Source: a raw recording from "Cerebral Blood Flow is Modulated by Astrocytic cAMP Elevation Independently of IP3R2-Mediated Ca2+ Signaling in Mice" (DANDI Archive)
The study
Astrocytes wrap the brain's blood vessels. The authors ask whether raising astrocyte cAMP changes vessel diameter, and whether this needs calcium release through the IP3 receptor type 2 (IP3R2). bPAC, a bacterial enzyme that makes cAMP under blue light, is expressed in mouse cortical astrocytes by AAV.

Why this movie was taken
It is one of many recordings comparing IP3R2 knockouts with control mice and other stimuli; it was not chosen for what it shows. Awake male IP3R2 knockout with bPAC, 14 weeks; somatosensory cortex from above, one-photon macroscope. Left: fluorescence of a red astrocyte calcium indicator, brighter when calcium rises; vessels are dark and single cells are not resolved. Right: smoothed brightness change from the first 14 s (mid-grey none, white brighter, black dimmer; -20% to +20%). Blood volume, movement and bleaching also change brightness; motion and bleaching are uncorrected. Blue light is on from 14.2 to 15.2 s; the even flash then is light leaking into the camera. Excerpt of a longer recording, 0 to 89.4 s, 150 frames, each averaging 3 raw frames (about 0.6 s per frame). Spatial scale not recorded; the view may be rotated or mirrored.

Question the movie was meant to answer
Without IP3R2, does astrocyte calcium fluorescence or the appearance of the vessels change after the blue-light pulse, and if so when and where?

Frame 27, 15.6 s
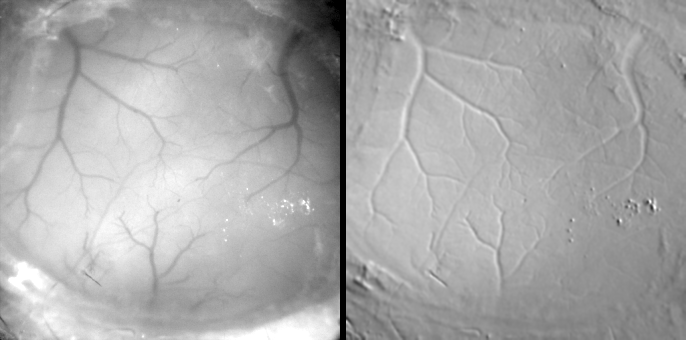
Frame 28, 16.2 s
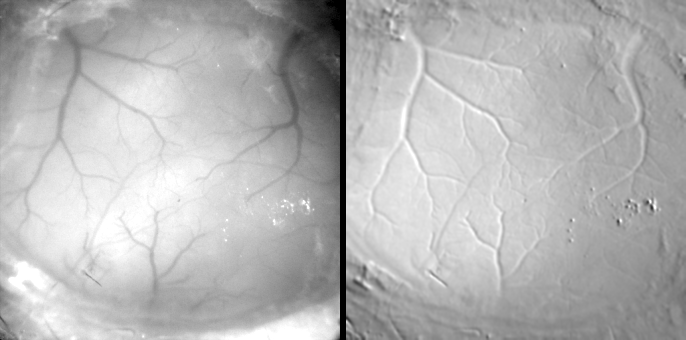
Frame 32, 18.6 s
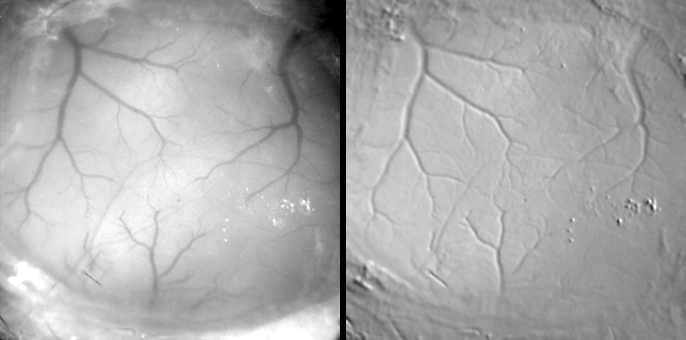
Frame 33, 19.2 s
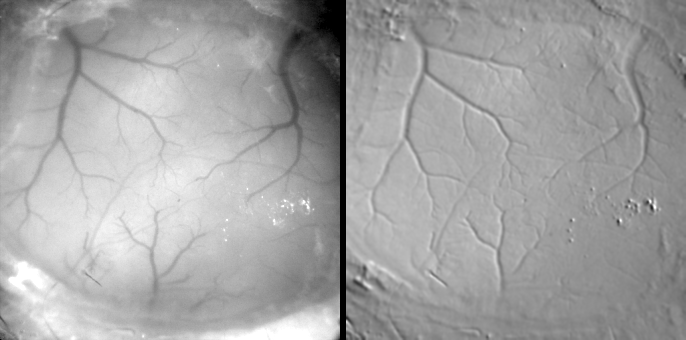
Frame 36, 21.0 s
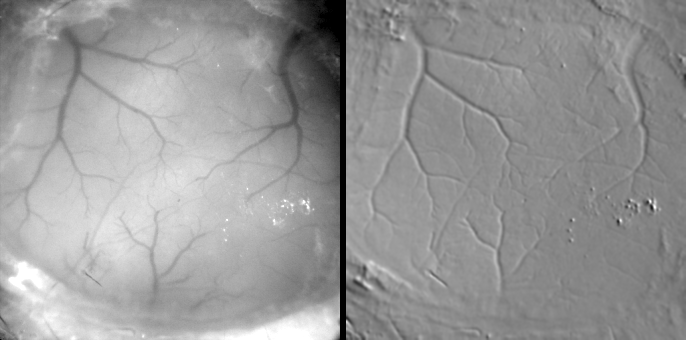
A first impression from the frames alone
A second, diffuse brightening grows in the dark after the pulse, without IP3R2. Seen: after the flash the tissue first dims, then brightens again from 16.2 s. It peaks at 16.8 to 17.4 s, about 15% above the pre-pulse average on the left and about 3% at the far right, and returns to baseline by about 22 s. The earlier light leak was nearly uniform, including over the rim, whereas this rise is graded and mostly confined to cortex. Known: IP3R2 is the main release route for Gq-evoked astrocyte calcium, and it is missing here. Notes on other recordings describe a smaller rise at the same delay in this mouse, in other knockouts and in a wild type. Inference: IP3R2-independent astrocyte calcium is possible, for example calcium entry or another release route gated by PKA or Epac. A slow light effect on the indicator or flavin autofluorescence could also do it, but simple decay from photoactivation would not grow in the dark. Movement in this recording may have enlarged the rise.

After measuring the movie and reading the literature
Brightening keeps growing after blue light ends
After a one-second blue flash, a patch of mouse cortex usually keeps getting brighter in the dark for one to two seconds, in two mice that lack the main astrocyte calcium-release channel and in one normal mouse, but no light-only control is available to show that it is calcium.

First, what is missing: no movie shows the pulse without bPAC or with a calcium-insensitive red protein, so calcium and cAMP dependence are untested.

The observation itself is real. In this knockout mouse the cortex flashes evenly during the pulse (leak), then a patch in the left and lower-centre cortex stays bright and brightens further in the dark. Subtracting the weakest from the strongest region removes most even leak and whole-field change: this focal signal is 1.1% during the pulse, 7.2% in the first dark frame and 11.8% at 16.8 s. The growth does not depend on how the patch is chosen, and none of 96 later intervals matched it. A lasting shift of about 2 px occurred at the pulse; registration leaves the rise intact.

All five pulse movies show a focal signal after the light. Four of five show clear growth in the dark; the fifth, rec_108, does not (8 of 96 control intervals as large). Recordings 106 and 108 share vessels, so these are probably two knockout mice and one wild type. Focal peaks elsewhere are 3.3 to 6.5%, so the main movie, which moved, is an enlarged example. Similar timing in the wild type means that IP3R2 is not required for the signal; one animal cannot show whether it contributes.

Startle is a poor explanation: in the same mouse, events 60 s apart gave a focal change of at most 0.27%, although the view matched only roughly and a spontaneous event in the main movie reached about 1.5%. Blood is unlikely to explain it: growth remains after the baseline-fluctuation map is fitted out and vessel contrast shows no consistent change, though both are indirect and the main movie's contrast shifted in the expected direction.

Calcium and photophysics cannot be separated. Many red indicators brighten under blue light without calcium. A one-phase light product cannot grow after the light, and purified R-GECO1 decays faster than this. Accumulating cAMP followed by calcium would fit (inference). Yet more than half of the peak is present in the first dark frame in every movie, a multi-step product is possible, and the indicator is unnamed.

The source paper was not retrievable; its title addresses IP3R2-dependent calcium. The nearest results opened are R-GECO1 photoactivation and Gs-DREADD calcium. What is left as new is delayed growth in vivo, without IP3R2. The decisive test is the same pulse without bPAC.

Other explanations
(1) Slow or multi-step indicator photophysics, about 35%. For: mApple-based red indicators brighten under blue light without calcium; focal, light-locked, similar in both genotypes, mostly present in the first dark frame; rec_108 lacks clear growth. Against: purified R-GECO1 is one-phase with tau 0.56-1.0 s; one-phase models fail. A mixture with calcium is plausible. (2) Light-evoked arousal or movement, about 15%. For: the main mouse moved at the pulse; a spontaneous 66 s event raised the patch 3.6% and the low region 1.8% (focal peak about 1.5%); cortical blue light dilates arterioles in awake control mice. Against: the focal rise occurs in movies without shift at that time; startle gives at most 0.27%, though that view matched only roughly (ncc 0.36) in 2 s frames. (3) Haemoglobin change, about 10%. For: a whole-field component; in rec_087 the growth map resembles baseline fluctuation (r 0.77). Against: growth remains after fitting out that map (rec_087 +1.06, SD 0.18); vessel contrast changed -0.15 to +0.31 points without one direction. That test is weak: calibration r 0.07-0.73, and in the main movie +0.31 is the expected sign and larger than its noise (0.21), though below the 0.9-1.9 predicted. (4) Leak, rigid shift or saturation alone, under 5%. (5) Indicator sensing cAMP or pH: untestable here.

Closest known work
NEAREST OPENED: PMC3586699 (passages): R-GECO1 brightens after a 1 s 488 nm pulse without calcium, decaying with tau 0.56-1.0 s. Same stimulus length and appearance; left as new here is growth after the light and slower decay, in vivo, in astrocytes. PMC10083367 (passages): review; Gs-DREADD raises calcium in hippocampal astrocytes by unknown means, another Gs receptor does not. Left as new, if calcium: bPAC rather than a receptor, cortex, and no need for IP3R2. Others opened in passages: PMC4846379 jRGECO1a photoswitches, jRCaMP1a/b do not; PMC13167472 jRGECO1a and RCaMP3 photoswitch; PMC4169180 light-driven beta2 receptor in cultured astrocytes, cAMP-Epac-PLC crosstalk suggested; PMC6981284 Gs-DREADD raises cortical astrocyte cAMP; PMC10487464 blue light dilates arterioles in awake controls. Abstract only: PMC5471599 cAMP sensitises all IP3 receptor subtypes; PMC5544736 red cAMP sensor used with light-made cAMP.

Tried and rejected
Rigid registration: rise remains. Leak map as source: r -0.23 to 0.25 across five movies. Circular mask choice: masks from frame 27, later frames or the paired recording give the same result. One-phase photoswitching of any tau from 0.56 to 6 s: cannot grow after light. Vessel contrast: no consistent change, weak test. Startle as a no-light comparison: small focal change. Equal-leak comparison as proof against photophysics: rejected, since baseline fluorescence also fell. 'Three further knockout animals': withdrawn, two recordings share vessels. Genotype difference: not attempted with one wild type.
PROCESSING: three raw frames at 5 Hz are averaged into 0.6 s, so onset cannot be timed more finely, but frame 27 lies after the light and averaging cannot make later frames rise. Projection is not involved (one-photon view), but depth is summed, so out-of-focus and movement effects remain possible. The excerpt omits earlier and later raw frames, so bleaching history and recording order are unknown.

